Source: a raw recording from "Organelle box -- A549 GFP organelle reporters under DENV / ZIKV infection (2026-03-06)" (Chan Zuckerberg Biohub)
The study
Live human A549 lung adenocarcinoma cells, each well carrying one GFP-tagged organelle marker, were imaged in 3D every 6 h under Dengue virus, Zika virus or no infection. The collection covers several markers and conditions; this is one of 9 Dengue fields with this marker, all from well C4. Fields of one well may overlap and are not independent replicates. The field was not chosen for what it shows and may be uneventful.

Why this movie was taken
It records the ATG101 marker in the Dengue-virus well. Left: GFP-tagged ATG101, a marker for autophagosome formation sites, as a maximum projection that may not span the cells' whole depth (gamma 0.7; brightest parts can saturate). Right: label-free phase of the same field, one plane. No channel reports which cells are infected. Only 4 frames: 0, 6, 12 and 18 h after the first frame; filming began a few hours after virus was added (exact delay and dose not given). Scale 0.353 µm per pixel. Cells can move, divide or detach unseen between frames. Bleaching, drift and focus are uncorrected.

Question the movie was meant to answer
In a virus-exposed well, do the ATG101 signal's distribution and brightness, or the cells' number and shape, change over 18 h, and if so how?

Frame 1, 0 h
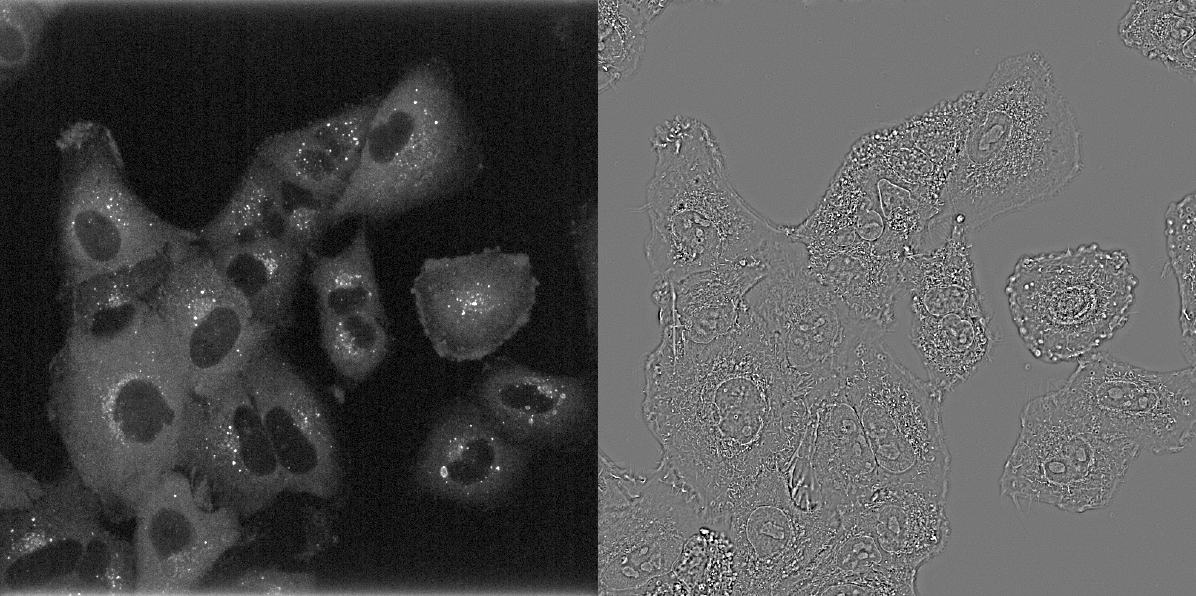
These A549 cells carry GFP-tagged ATG101, a subunit of the ULK1 autophagy-initiation complex with ATG13, FIP200 and ULK1. From other work, ATG101 binds and stabilises ATG13, and mTORC1 holds the complex inactive in well-fed cells [PMC3330011]. When nutrient shortage or stress lifts that inhibition, the complex gathers from the cytosol at ER-associated sites where autophagosomes form. Dengue virus replicates on invaginations of the same ER and has been reported to induce and need autophagy [PMC3185800], although knockouts in HeLa cells suggest it can bypass ULK1 itself [PMC6334974]. Whether ATG101 redistributes as infection proceeds is therefore an open question.

At this point most ATG101 is a dispersed cytosolic pool, with most nuclei darker than the cytoplasm. Nearly every cell also holds puncta, mostly clustered beside the nucleus; the largest cell of the colony instead has a fine granular crescent along one side of its nucleus. Puncta number and diffuse level differ between neighbours, probably reflecting expression and basal autophagy. Some bright spots could be lysosomal autofluorescence or tag aggregates. The two touching cells outside the colony also hold several ring-shaped bodies, the brightest about 2 by 4 µm. That is large for a single new autophagosome, so these may be swollen endolysosomes or autolysosomes.

Phase shows mostly spread, attached cells with intact nuclei and nucleoli. A few are densely granular and one isolated cell has a beaded margin, but no widespread cell damage is evident. Virus was added hours ago, so this is not an uninfected baseline, and no cell can be called infected.

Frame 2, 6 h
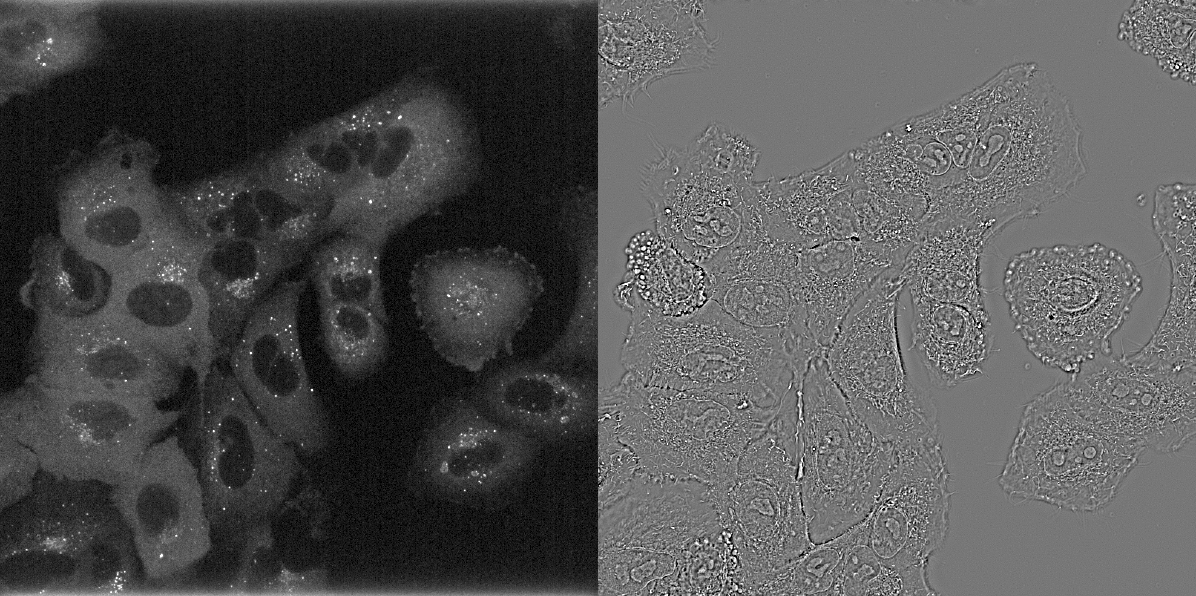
The ATG101 pool shows no shared redistribution over these six hours: most cells keep a diffuse cytosolic signal with puncta beside the nucleus, and the density of bright puncta over the cells is essentially unchanged. The bright ring-shaped body is still beside the same nucleus, dimmer but similar in size, and other rings persist in both cells of that pair. These are therefore long-lived compartments rather than passing autophagosome formation sites.

The main change is probably a division. Where the largest cell had one big nucleus and a granular crescent, two smaller nuclei now lie one above the other with a cell border between them in phase, each with its own ATG101 cluster. Their nuclei contrast less with the cytoplasm than most neighbours' do. Cytosolic ATG101 could have mixed in when the nuclear envelope broke down, but the parent nucleus already showed nearly the same level, so the weak contrast may be inherited from that cell's expression or thickness. Mitosis itself fell between frames.

Nearby, two cells whose nuclei lay side by side have moved apart. A small cell at the colony edge has contracted into a compact, coarsely granular body with its puncta in a nuclear indentation. That could be infection stress, unrelated injury or retraction; the other cells remain spread.

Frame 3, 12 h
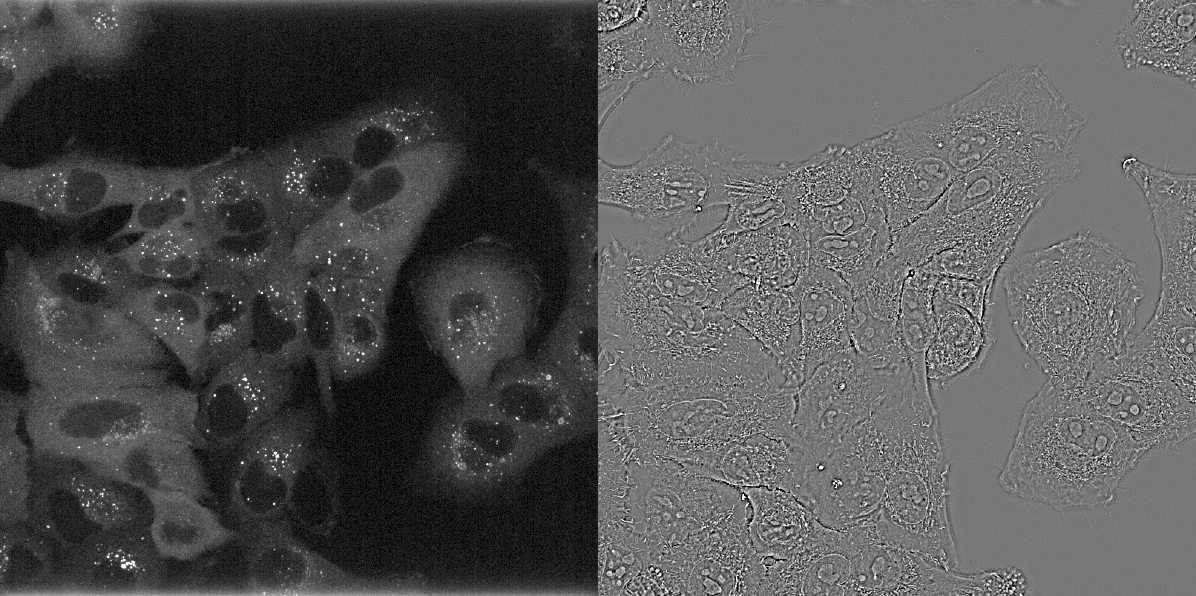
The colony is remodelling and becoming more crowded, while ATG101 keeps its basic pattern of a diffuse cytosolic pool with puncta beside nuclei. More small cells and nuclei now pack its middle and upper edge, with roughly 34 nuclei in the field against about 27 six hours earlier. Unseen divisions and inward migration could both contribute, and many cells cannot be matched.

The two probable daughters have moved apart, their nuclei now about 30 µm from centre to centre instead of about 20, each still with a fine granular ATG101 cluster. One nucleus looks larger, fitting growth and flattening after mitosis; the other is irregular in phase and still faint. Neither has become darker relative to its cytoplasm.

The isolated cell with the beaded margin has smoothed its edge and extended to touch the pair beside it, so that blebbing or retraction was reversible rather than early death. The compact granular cell at the colony edge has probably respread too: a flat cell with the same dim ATG101 level, dark nucleus and tight cluster of puncta lies in its place.

Bright puncta are more numerous across the field, by over a third per area of cell, but not larger, and the pair's own puncta hardly changed. Nuclei rose by about a quarter, so crowding explains much of the increase; thickness or focus could add to it. It is not good evidence of more autophagy initiation.

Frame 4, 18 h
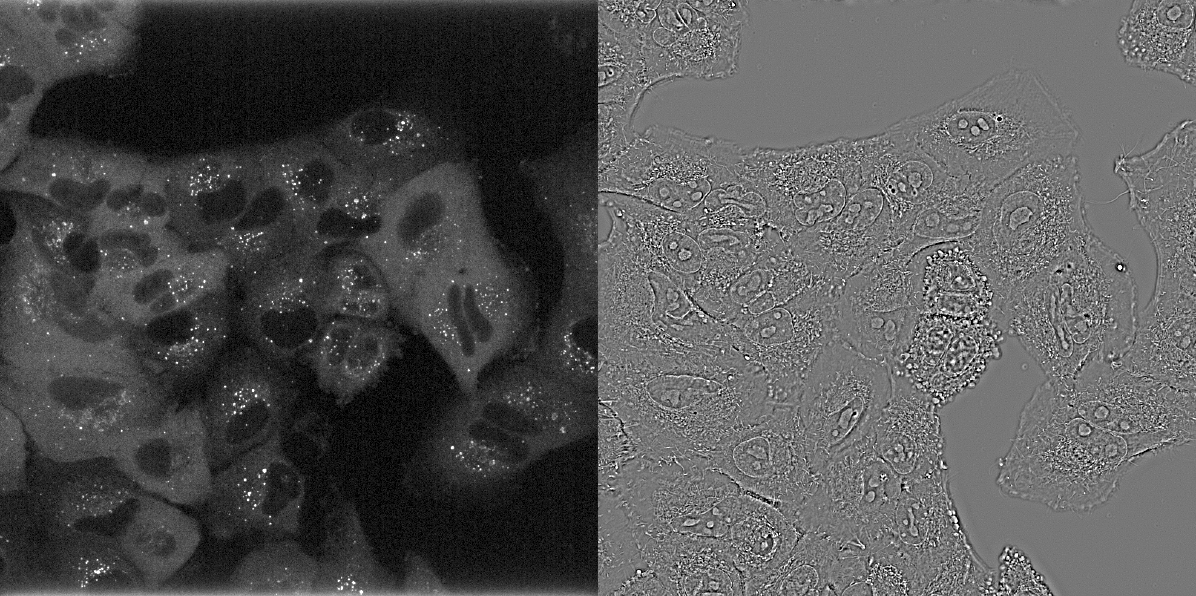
The colony is closing up while a few cells contract, yet ATG101 still shows no shared redistribution. At the colony's free margin, two adjacent bodies have become compact and coarsely granular, their edges studded with blebs. Six hours ago this place held small crowded cells with smooth margins, so the blebbing is new here. Phase resolves two outlined nuclear profiles in each body, which are the dark compartments that ATG101 puncta surround; each body is therefore binucleate, recently divided, or two tightly packed cells. They retain diffuse ATG101, so their membranes have probably not ruptured. Stress, early death, infection or crowding could explain this; flat neighbours argue against a colony-wide effect.

The formerly isolated large cell now abuts the colony, met by the cell with bright diffuse ATG101 that has spread toward it. Where it had one broad nucleus with granular ATG101 around it, two long, narrow nuclei lie side by side, with a separate cluster of puncta on the outer side of each. Paired clusters favour a division between frames, perhaps with incomplete cytokinesis, but nuclear folding or cell overlap is not excluded.

The rise in puncta seen at 12 h has not continued: their density over the cells is level, and the pair below this cell has fallen back to about its starting number. That weakens the case for progressive autophagy induction.

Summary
ATG101 works in the ULK1 complex, which, in other work, gathers at ER-associated sites to start autophagosomes when nutrients fall or stress rises. Throughout this movie, ATG101 stayed mainly a diffuse, largely nucleus-excluded pool, with puncta beside most nuclei and strong cell-to-cell variation. A few micrometre-sized labelled rings persisted for hours in two touching cells, so they are unlikely to be autophagosome formation sites. Between 0 and 6 h, the largest cell was replaced by two smaller nuclei, probably through an unseen division, while one edge cell contracted. By 12 h that edge cell had probably respread, more small cells packed the colony's middle, and the isolated cell had smoothed its beaded margin and reached its neighbours. By 18 h the formerly isolated cell touched the colony and held two narrow nuclei, while two bodies at the free margin were compact and blebbing. A granular pair occupied almost the same place at 0 and 6 h, but without such blebbing, and smooth-edged cells lay there at 12 h, so the contraction is a late change.

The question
The movie answers this partly. ATG101's pattern does not change: diffuse brightness over the cells stays within about 5% across the four frames, though bleaching and focus are uncorrected. Bright puncta per area of cell rise by about a third, mostly between 6 and 12 h, without growing larger. Nuclei also rise, from about 25 to 40, leaving roughly 11 to 13 bright puncta per nucleus, so the rise mainly follows crowding. The three uninfected fields compared gain about 5 to 23% in puncta per area and also fill up, and two other dengue fields gain 9 and 22%; fields differ too much to assign the excess here to virus. Probable divisions, migration or both fill the field. Most cells remain spread, and contraction is confined to a few, at 6 and 18 h. Uninfected wells also contain blebbing cells. Without an infection reporter, no change in this field can be assigned to dengue. Six-hour gaps could also hide brief autophagy responses.

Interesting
1. Cells with bright diffuse ATG101 often hold fine granular clusters, whereas several dimmer cells have coarse puncta (0, 12 and 18 h), though a few small bright cells with coarse puncta are exceptions. Expression level may alter complex assembly, or bright cytosol may mask puncta. Low confidence. Measure puncta against total GFP in 3D, with FIP200 and WIPI2 staining.

2. The probable daughters' nuclei contrast weakly with cytoplasm at 6 h and still do at 18 h, with no clearing over 12 h. The parent nucleus already had a similar signal, so trapping at mitosis followed by slow export fits poorly. Cytoplasm above or below the nuclei, or a lasting nuclear pool in this lineage, fits better. Low confidence. Image optical sections through division, with a nuclear marker.

3. The isolated cell's beaded margin persisted at 0 and 6 h, then gave way to a smooth, extended edge by 12 h. The recovery is fairly certain; its cause is not. Uninfected fields also start with beaded cells and become smoother by 18 h, so recovery after plating or handling is plausible. The area of coarse, granular cells at 18 h was slightly greater in three dengue fields than in three uninfected ones, but the dengue fields share one well and the gap depends on how coarse is defined. Very low confidence. Score blebbing across more wells and stain for dengue antigen afterwards.

